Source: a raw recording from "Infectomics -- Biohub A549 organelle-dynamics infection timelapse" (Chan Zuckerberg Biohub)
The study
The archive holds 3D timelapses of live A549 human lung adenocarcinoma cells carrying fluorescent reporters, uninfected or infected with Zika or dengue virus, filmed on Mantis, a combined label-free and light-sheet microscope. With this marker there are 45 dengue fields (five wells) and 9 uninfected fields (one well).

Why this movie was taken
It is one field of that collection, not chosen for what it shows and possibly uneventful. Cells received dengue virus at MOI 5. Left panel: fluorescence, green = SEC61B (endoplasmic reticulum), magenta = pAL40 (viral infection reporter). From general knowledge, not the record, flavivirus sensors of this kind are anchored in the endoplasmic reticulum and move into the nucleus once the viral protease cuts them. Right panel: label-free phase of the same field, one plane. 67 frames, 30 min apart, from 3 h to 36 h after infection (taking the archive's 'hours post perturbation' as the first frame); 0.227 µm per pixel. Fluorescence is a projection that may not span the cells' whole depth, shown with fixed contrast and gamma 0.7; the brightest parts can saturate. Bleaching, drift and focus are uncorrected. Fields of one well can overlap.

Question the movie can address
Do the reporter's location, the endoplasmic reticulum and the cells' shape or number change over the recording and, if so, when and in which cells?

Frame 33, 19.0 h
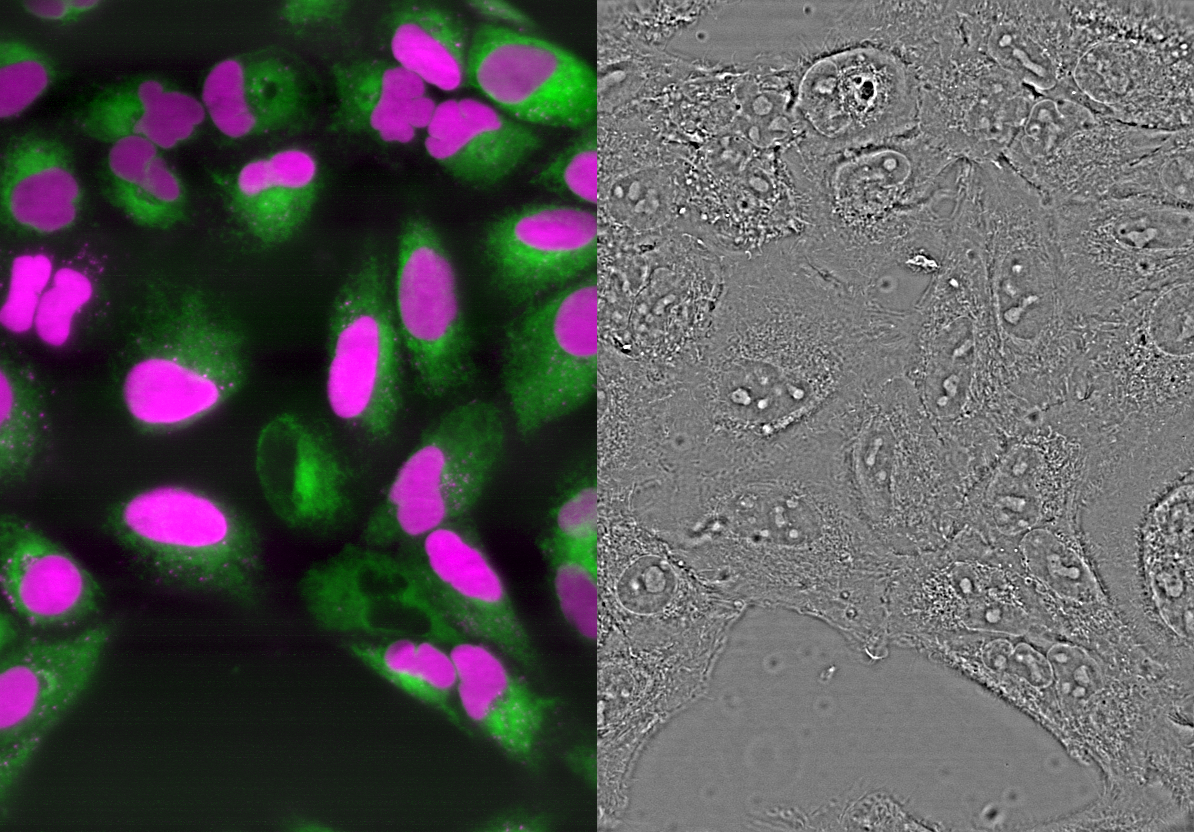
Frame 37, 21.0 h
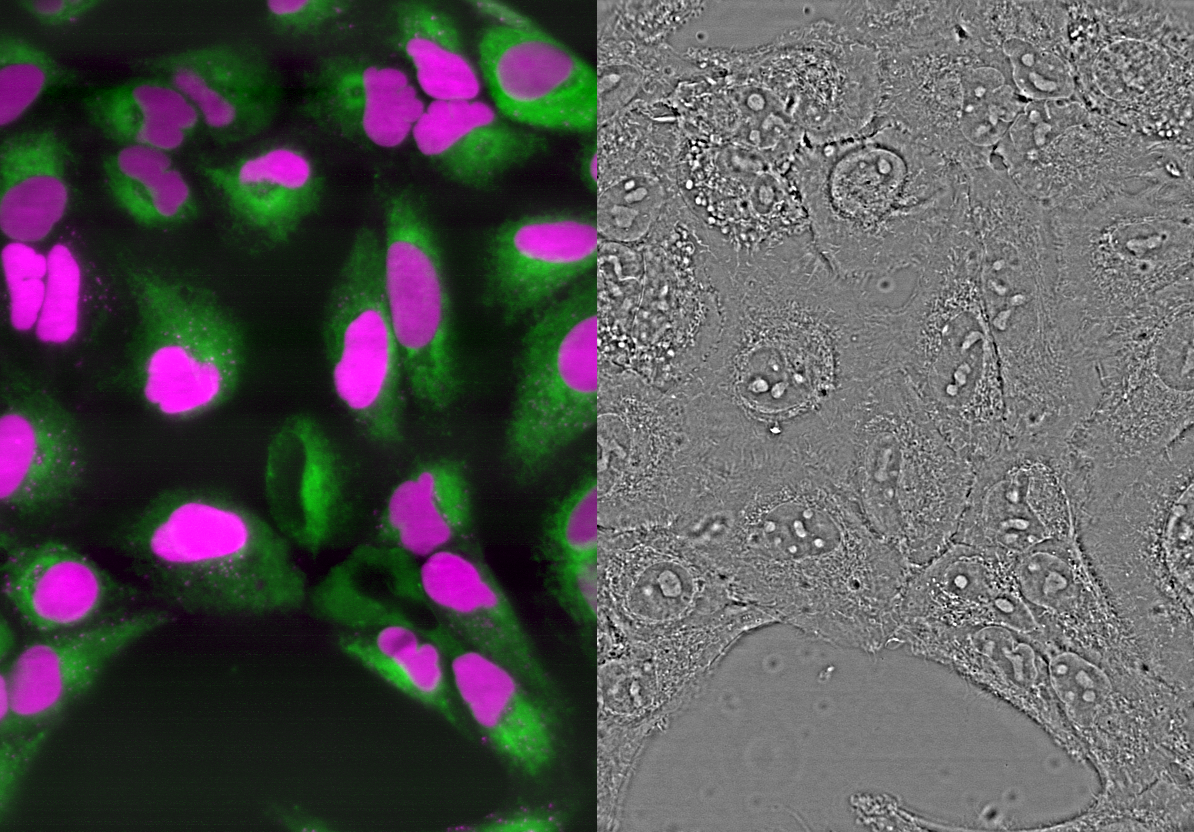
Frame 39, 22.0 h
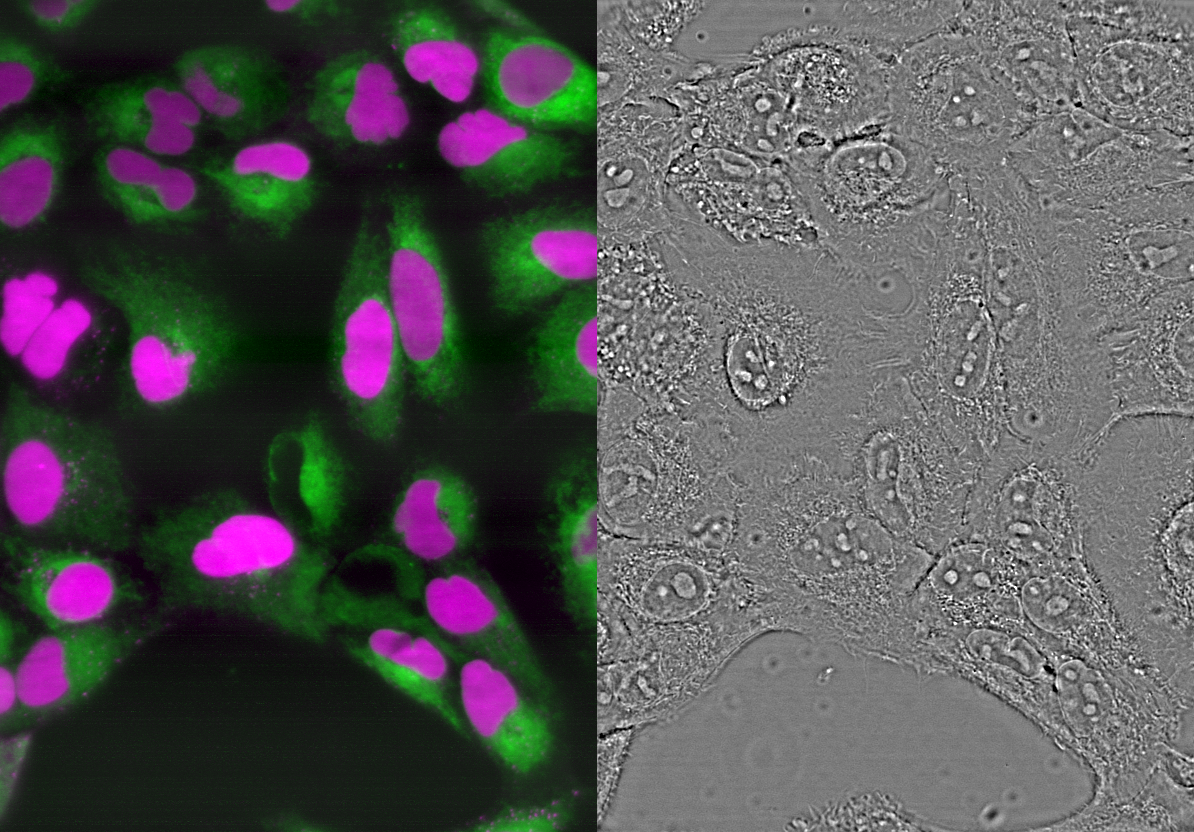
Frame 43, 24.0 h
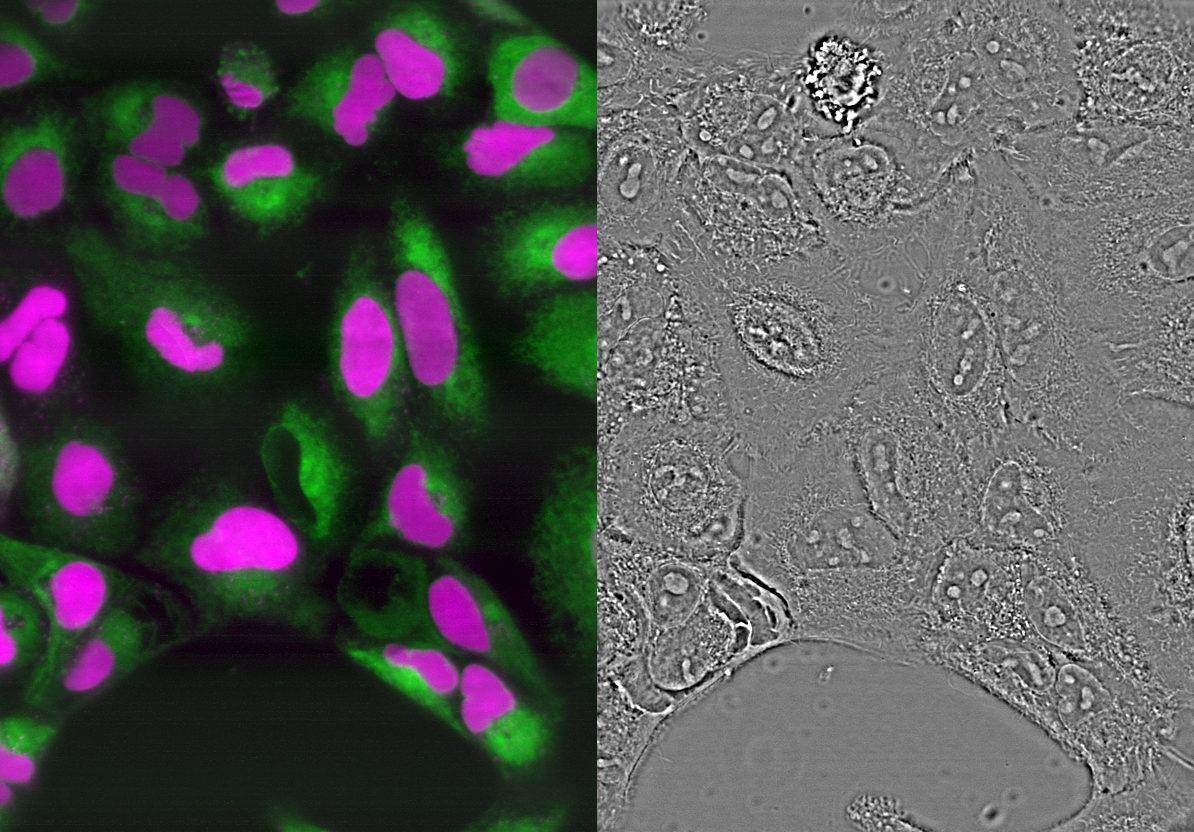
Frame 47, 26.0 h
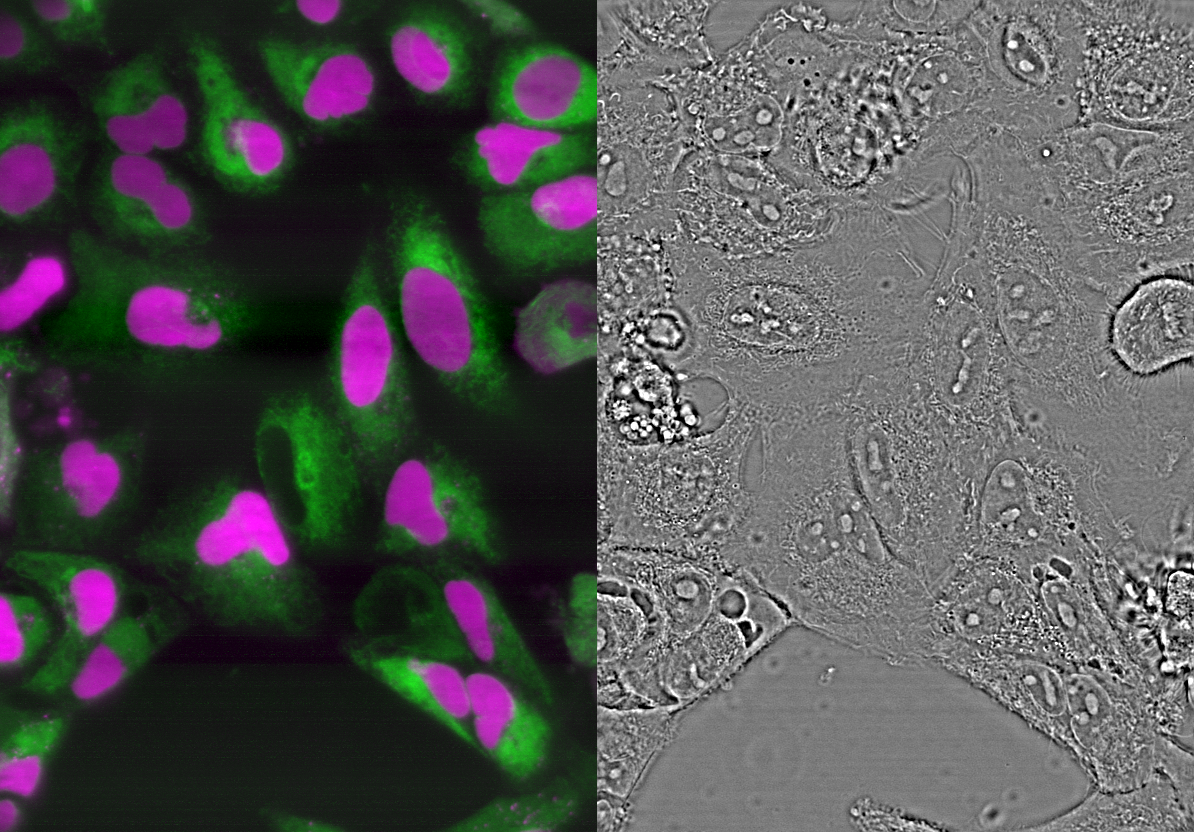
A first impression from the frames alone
A reporter-filled nucleus wraps around an ER-and-puncta cluster, becomes a crescent, then recovers to a smooth oval. Frames: the nucleus is teardrop-shaped at 19 h, notched by 20.5-21 h, a crescent around SEC61B and reporter puncta at 23.5-24.5 h, broadens from 25.5 h and is a smooth oval by 29-29.5 h, with no division and no obvious loss of nuclear reporter. Known: dengue gathers ER into perinuclear replication compartments, and centrosomes and motors can indent nuclei. Inference: a local force or crowding centre is assembled and then dismantled over about 10 h, without lasting nuclear-envelope failure. Uninfected cells in the experiment also indent, so only the depth, duration or frequency could be viral. Recovery was followed hours later by death, so the deformation was not an immediate death step.

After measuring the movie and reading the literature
A nucleus dents, then smooths out again
In one dengue-infected cell the nucleus folded around a patch of cytoplasm for about three hours and then became a smooth oval again; dents around similar patches also occur in uninfected cells, but whether infection changes how deep, long or reversible they are could not be measured.

What could not be tested comes first: there is no viral, lamin or centrosome marker, no 3D stack, and no reliable measurement of uninfected nuclei, so neither the cause nor a viral excess of denting can be judged.

The sequence itself is real, in one nucleus. It is nearly convex at 19-20 h, notched from 20.5 h, a crescent up to 3.7 µm deep at 24-26 h, and a smooth oval from 28.5 h, without division. The clear crescent lasts about three hours. The cell collapses at 35.5 h.

The projected area, even of the convex hull, falls by over 40% and recovers, while other nuclei stay near their size. Smallest area comes about two hours before the deepest dent, so the two are linked only loosely. Integrated nuclear reporter halves and returns. Saturation and a projection that may miss depth could produce this, through a nucleus that tilts, thickens or partly leaves the imaged slab. They could also exaggerate the hollow: phase shows granular content there, with nucleoli in the crescent, but one rim encloses both. The reader's 'no obvious loss of reporter' is therefore unproven either way.

Comparable dents occur without virus. In uninfected field_A_2_001001, four of four cells followed have nuclei concave beside ER and a reporter-rich patch, and dents are visible by eye in all five movies opened. One of those four becomes shallower as its nucleus grows; none of three with usable contours is shown to reach a smooth oval. The full smooth-dent-smooth sequence was tracked in 3 of 90 dengue tracks, two in this movie and one in another well. That contrast is not evidence for a viral effect, because control segmentation failed, but it also means full recovery is not shown uninfected.

ER in the hollow is 1.3-1.55 times its surroundings at the crescent, against 2.0-2.4 before the notch and 2.0-2.6 early in it. This gives no clear build-up and removal of an ER mass, though the early values do not exclude one.

I favour ordinary indentation by juxtanuclear organelles (about 60%). Folding at small size and smoothing on flattening is known elsewhere (PMC10308086; PMC12910434), but as a mechanism here it is inference, and it does not generalise: dented frames have smaller area in 12 of 25 dengue tracks and larger in 12. The nearest paper, PMC8699624, reports bean-shaped nuclei beside Zika viroplasms. What would remain new is recovery during dengue infection, resting on one cell followed closely. The reader's 'force centre assembled and dismantled' remains untested.

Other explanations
1. A dengue replication compartment presses on the nucleus and is later dismantled: about 17%. For: Zika viroplasms distort nuclei into a concave bean (PMC8699624); flavivirus ER clusters converge near the nucleus (PMC10754076); ER in the early notch reaches 2.0-2.6 times its ring; all 3 contour-supported full recoveries are in dengue movies, where segmentation works. Against: similar geometry in 4 of 4 uninfected cells followed by eye; ER enrichment was already 2.0-2.4 times before the notch and fell to 1.3-1.55 at the crescent; the dent vanished while reporter stayed nuclear. No viral marker.

2. Projection effect as main cause (nucleus tilts, or a lobe leaves the imaged slab, ER above or below): about 18%. For: integrated nuclear signal halves and returns; hull area falls too; a phase rim encloses the hollow. Against: granular phase texture in the hollow, nucleoli inside the crescent, gradual change.

3. Early death or envelope failure: about 4%. Against: smooth recovery, no spill, collapse 7 h later. One cell cannot test a link to death.

4. Segmentation, drift, splice or field-wide focus artefact: about 1%. Other nuclei are stable in area and the crescent is visible unprocessed.

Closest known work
Nearest, opened: PMC8699624 (passage read): Zika viroplasm; nucleus 'typically distorted into a concave bean-like shape adjacent to the viroplasm'. Same: flavivirus, concave nucleus beside an ER mass. Differs: Zika, viral markers present. Left as new: recovery to a smooth oval in a live dengue-infected cell; the passage read does not describe recovery.
PMC10308086 and PMC12910434 (opened): excess lamina folds in rounded nuclei and smooths as nuclei flatten; deep indentations possible. No virus, other cells.
PMC10754076 (opened): live ER clusters converge into perinuclear Zika compartments, independent of microtubules; no indentation in passages read.
PMC13288479 (opened): West Nile and Zika vesicles cluster on one side of the A549 nucleus at the organising centre; no dent in passages read.
PMC10766649 (opened): SUN2 needed for perinuclear ER/cytoskeleton rearrangement; no shape recovery in passages read.
PMC11647624 (opened): vimentin in nuclear concavities; A549 dysmorphia after TGF-beta needs vimentin.
PMC13751303 (opened): transient nuclear fluctuations near centrosomes after cisplatin.
PMC9640912 (opened): live dengue ER reporter; searched words for nuclear shape not found.
PMC3447744 (abstract only): cytomegalovirus kidney-shaped nucleus around an assembly compartment.

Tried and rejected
Automatic segmentation of uninfected nuclei as dark holes in SEC61B missed many nuclei, drew false contours and missed the visible focal crescent, so no infected-versus-uninfected rate is reported. Seeded control contours: usable for A in most frames (frame 23 leaked), noisy for B, imperfect for C, failed for D (by eye only). Automatic dengue tracking lists 26 dented tracks of 90 in four movies; several are merges of touching nuclei (solidity 0.55-0.78 with area jumps), so 26 is not a clean count. Only 3 of the 26 are smooth both before and after, and tracking starts at frame 24, so earlier smooth phases are missed. The three full-sequence tracks other than the focal one were not each inspected by eye. Focal tracking jumps to a neighbour at frames 66-67; those rows of a check are discarded. A footprint-driven account as a general rule is not kept: 12 of 25 dented tracks are smaller when dented, 12 larger.

